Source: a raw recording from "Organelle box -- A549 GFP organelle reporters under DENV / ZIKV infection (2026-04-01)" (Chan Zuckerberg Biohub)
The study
Live A549 human lung adenocarcinoma cells, each well carrying one GFP-tagged organelle marker, were imaged in 3D on a spinning-disk confocal in uninfected, Dengue-virus and Zika-virus wells.

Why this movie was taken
It is one field among many in a time-course collection of organelle reporters under infection, and was not chosen for what it shows. This field is from Zika virus well A6; 17 Zika fields (wells A5, A6) carry this marker, with uninfected and Dengue fields for comparison. Left: GFP-tagged SEC61B, marking endoplasmic reticulum, as a maximum projection that may not span the full cell depth, shown with gamma 0.7 and fixed contrast; the brightest parts can saturate. Right: label-free phase, one plane. Scale 0.352 µm per pixel. There are only 4 frames, at 0, 6, 12 and 18 h after the first; filming began a few hours after virus was added (exact delay and dose not given). No channel reports which cells are infected. Cells can move, divide or detach unseen between frames. No bleaching, drift or focus correction was added.

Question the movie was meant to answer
Do the distribution and brightness of the endoplasmic reticulum marker, or the shape and number of cells, change over 18 h in a Zika-virus well, and if so, when and in which cells?

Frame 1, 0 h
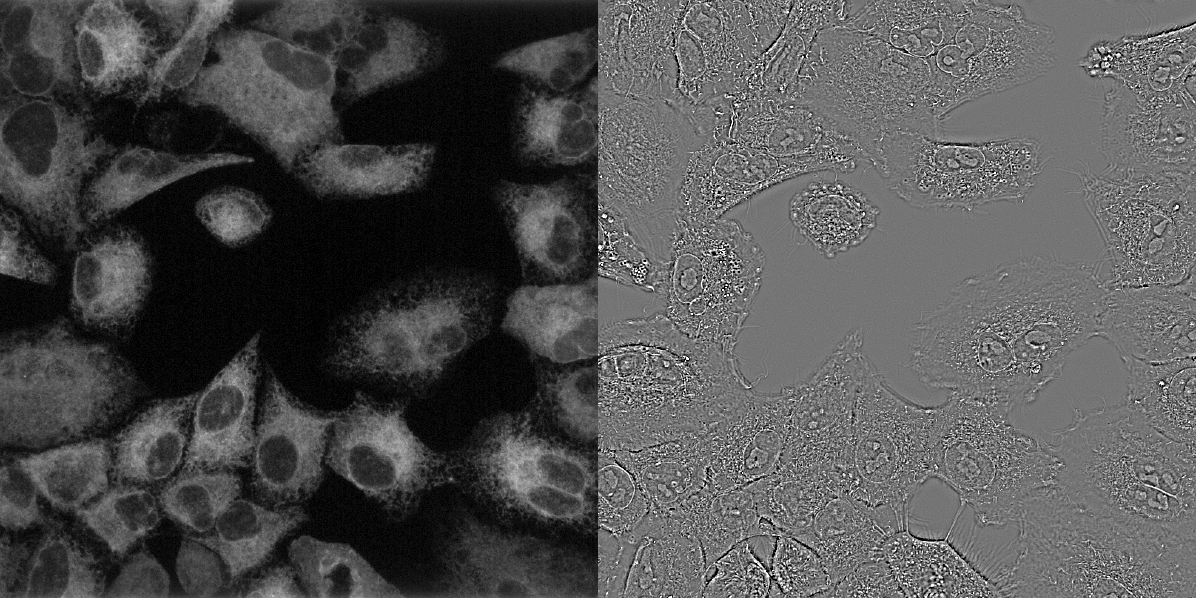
These A549 cells carry GFP on SEC61B, a small tail-anchored subunit of the Sec61 channel that passes newly made proteins into the endoplasmic reticulum (ER), so the reporter outlines ER membrane, including the nuclear envelope. Zika virus depends on this organelle: from other work, its single polyprotein is threaded into the ER membrane, its RNA is copied in pockets invaginated from that membrane, and new particles bud into the lumen. Infected cells often gather ER beside the nucleus, and some later vacuolate or die. The experiment asks whether such remodelling or cell loss appears over 18 h.

At this point, a few hours after virus addition, the ER looks largely ordinary. SEC61B rims the dark nuclei, is densest around them, and thins outward into a lacy network. Most cells are spread and attached, with nucleoli visible in phase, around a cell-free gap. One small, compact cell in the gap has a ruffled margin; it could be poorly spread, migrating or stressed. At the lower edge, an angular cell on retraction fibres has smooth SEC61B that is excluded from a central bar, with dense bodies there in phase. It is probably in mitosis, so the culture is dividing at the start. SEC61B brightness differs widely between cells, probably reflecting reporter expression and cell thickness. Several cells have brighter ER packed against an indented nucleus; uninfected wells show the same packing at this time, so it needs no virus to explain it.

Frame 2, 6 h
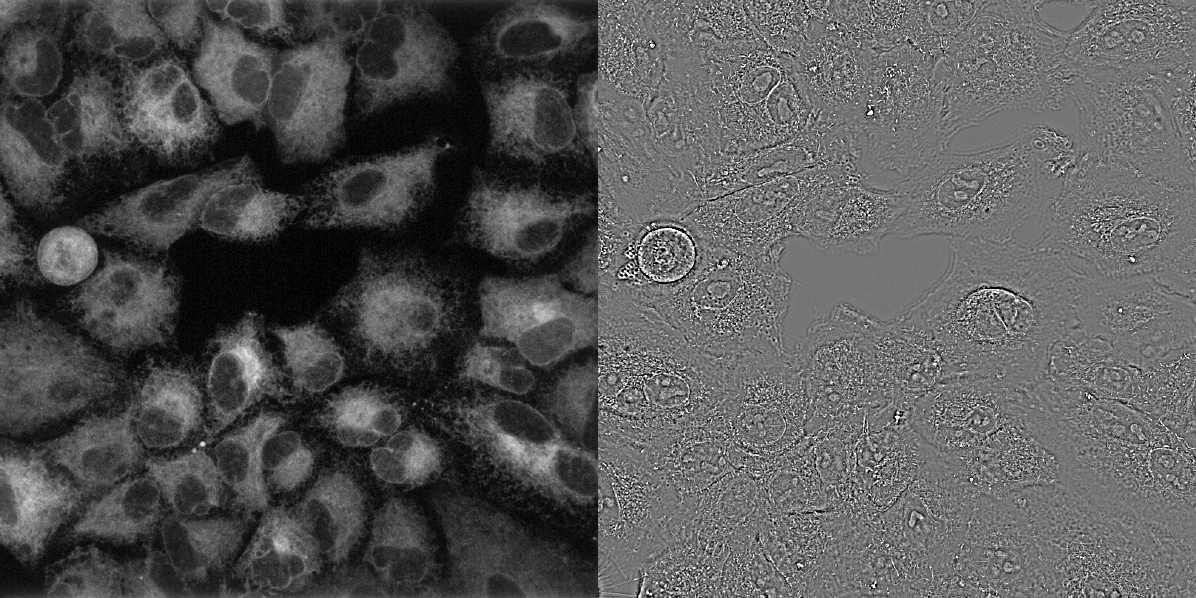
The cells have spent these six hours migrating and spreading rather than dying. The central gap has shrunk to about a third of its area as surrounding cells moved in, much as gaps fill in uninfected wells, and the field is more crowded, by division, immigration or both. The compact, ruffled cell is no longer recognisable. It may be the cell now flattened against the elongated neighbour at the gap's upper edge, which would favour spreading over stress, but six hours is too long to be sure.

ER remains a lacy network with intact nuclear rims in most cells. One cell at the gap's lower edge, probably the pointed one seen earlier, now packs SEC61B into a bright crescent beside its nucleus. In Zika-infected glioblastoma cells the same reporter marks such a crescent at the replication sites (PMC7708840), but repolarisation or local thickening could also do it. At the right, a broad, flat cell has begun to gather SEC61B into a small juxtanuclear patch, about three times as bright as the rest of its ER, where at 0 h there was only a diffuse brightening.

At the left, one cell is spherical, with bright SEC61B and no clear nuclear rim. That fits mitotic rounding with the nuclear envelope dispersed into ER, or a detaching, dying cell. Rounding alone also concentrates signal, so its brightness need not mean more ER.

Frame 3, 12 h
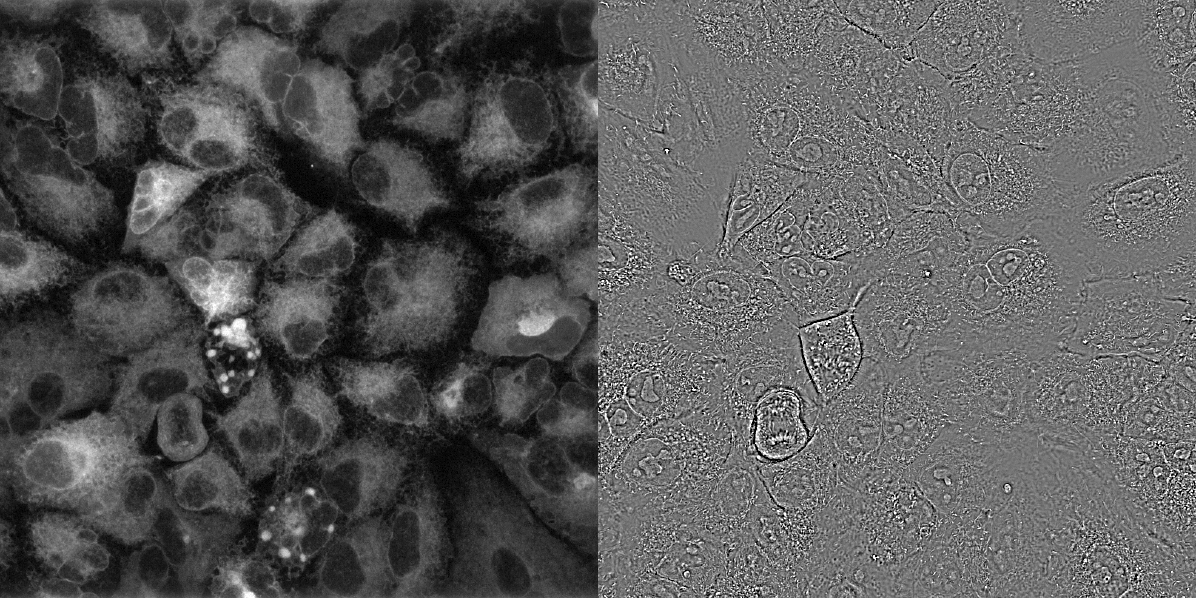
ER architecture has now changed sharply in a minority of cells. At the closed gap's lower edge, a shrunken, angular cell has lost its lacy SEC61B network and nuclear rim, leaving bright globules in a depleted background. It lies near the 6 h crescent cell and may be that cell, now degenerating. A second cell, lower down, holds similar globules around a lobed nucleus whose rim is intact. It is granular in phase but still flat, so its ER looks gathered into scattered clusters rather than destroyed. In the right-hand cell, the moderate juxtanuclear patch has condensed into a dense, sharply bounded mass of about 70 µm², and a few other cells hold smaller bright patches. In Zika-infected HeLa cells, ER clusters at several sites and merges into perinuclear replication compartments of 50–300 µm² (PMC10754076). Overexpressed ER membrane proteins can also stack membranes by themselves, but uninfected fields at this time hold almost no masses this bright. That favours infection over the reporter alone, without showing which cells are infected.

Most cells keep ordinary ER, and migration has closed the gap. An elongated, rounded cell excludes SEC61B centrally and shows two bands in phase, probably separating chromosomes, so division continues. The 6 h sphere is gone; two compact, bright cells nearby with lobed nuclei could be daughters of a faulty mitosis, but that link is a guess.

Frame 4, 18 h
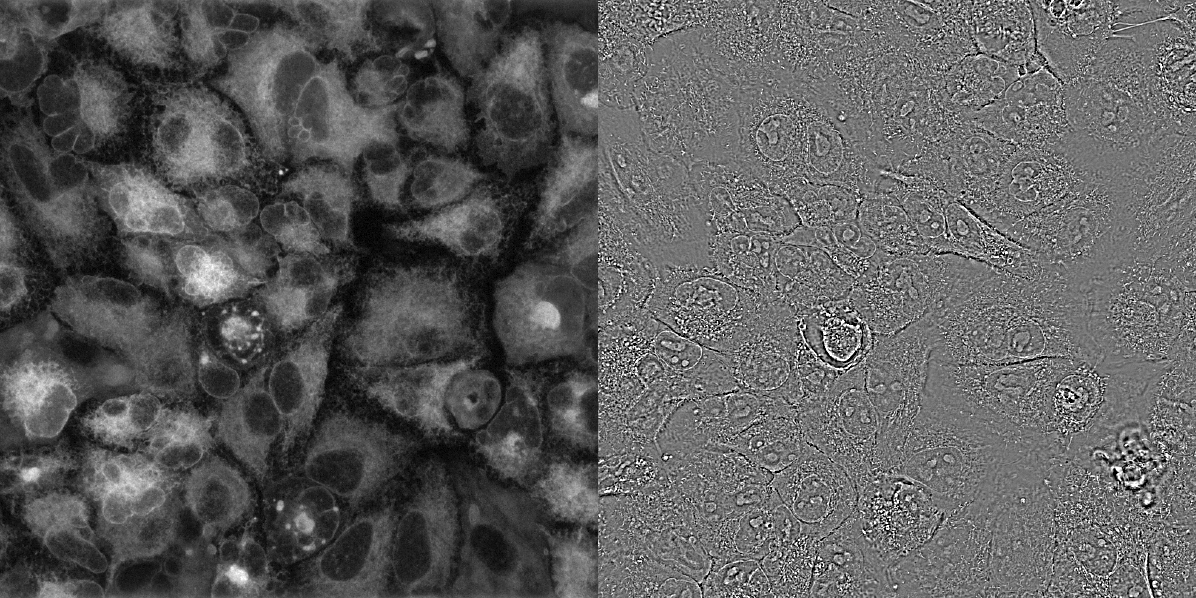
The two globule-bearing cells now part ways. The shrunken one has rounded up, its SEC61B gathered into a central clump ringed by small spots, most likely late degeneration. The lower one keeps its lobed nuclear rim and nucleoli, while its scattered globules have given way to one dominant juxtanuclear clump with a few small satellites. That resembles the merging of ER clusters described in Zika infection more than death. Its granularity in phase, already present at 12 h, has coarsened, so decline is not excluded.

The dense mass in the right-hand cell persists, rounder but no smaller at about 75 µm², while that cell stays flat, so it is not an immediate step to death. The ER around it has dimmed by about a fifth, perhaps as membrane was drawn in. Compact juxtanuclear masses mark several other cells, and more left-side cells pack bright ER beside lobed nuclei. Uninfected fields at this time lack such masses but do contain lobed nuclei, so dense packing is the better candidate for a viral effect.

A blebbed cluster at the lower right has no matching bright SEC61B, probably remains of a dead cell or one above the projection. The 12 h dividing cell is gone, probably having finished division. A new round cell with diffuse SEC61B may be mitotic, and at the top edge a cell excludes SEC61B from a bar that holds a row of dense bodies in phase, probably metaphase chromosomes. Most cells remain attached with lacy ER: damage is sparse and asynchronous.

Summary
The ER is a continuous membrane network that includes the nuclear envelope. Zika virus, from other work, makes its proteins, copies its RNA and assembles particles on it. At 0 h, SEC61B shows mostly lacy ER with intact nuclear rims in spread cells around a gap, and one cell is probably in mitosis. By 6 h cells had migrated inward and the field was more crowded. One cell had rounded, another held a bright ER crescent beside its nucleus, and a third had begun to gather a juxtanuclear patch. By 12 h the gap had closed and a probable division was under way. Two cells held bright SEC61B globules, one shrunken without a nuclear rim and one flat with its rim intact, and the 6 h patch had become a dense mass. By 18 h the shrunken cell had rounded, while the flat one had gathered its globules into one main clump. The dense mass persisted in a flat cell, and more cells, especially at the left, packed bright ER beside lobed nuclei. Most cells stayed attached with lacy ER, so severe change was sparse and asynchronous while migration and probably division continued.

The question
Partly. SEC61B distribution changes in a minority of cells: a crescent and a first juxtanuclear patch at 6 h, globules and a dense mass at 12 h, and more juxtanuclear packing at 18 h. Three uninfected fields show almost no masses this bright at any time, another field of this Zika well shows about as many, and a Dengue field shows more. This favours a viral effect over the reporter alone, but the uninfected fields are sparser and nothing identifies infected cells, so the cause in any one cell stays unproven. Average SEC61B brightness over cell-covered area rises only about 10%, against little or no rise in uninfected fields; crowding and overlap could account for that, and saturation is confined to tiny spots. Cell-free area falls from about a quarter of the field to 9% at 6 h and 1% by 12 h, with no mass loss afterwards; rounding and a blebbed cluster suggest only scattered death. Division, immigration and detachment cannot be separated at six-hour spacing.

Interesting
1. Lobed nuclei. Several cells, more noticeable after 0 h, have multilobed nuclei outlined by SEC61B, often beside packed ER. Uninfected fields contain them too, so lobing alone is not a sign of infection; faulty mitosis or deformation by crowded ER could cause it. The shapes are clear, but any excess here is not. Test: count lobed nuclei with a DNA dye every few minutes, with infection staining, at matched density.

2. Two fates for ER globules. One globule-bearing cell shrank and rounded; the other kept its nuclear rim while scattered globules became one main clump. The second sequence resembles the merging of ER clusters into perinuclear replication compartments in Zika-infected HeLa cells (PMC10754076), rather than death. The rearrangement is fairly sure, from one probably matched cell; its meaning is not. Test: image every few minutes with a luminal ER marker and a membrane-integrity dye, then stain for double-stranded RNA.

3. A persistent dense mass. The right-hand cell forms a patch by 6 h that becomes a mass of about 70 µm² by 12 h and keeps its size, growing rounder, to 18 h without rounding of the cell. It could be viral convoluted membrane or reporter-driven stacked ER; the near absence of such masses in uninfected fields favours the first. Persistence is fairly sure, identity is not. Test: correlative electron microscopy with double-stranded RNA and NS3 staining, comparing low-expressing and uninfected cells.

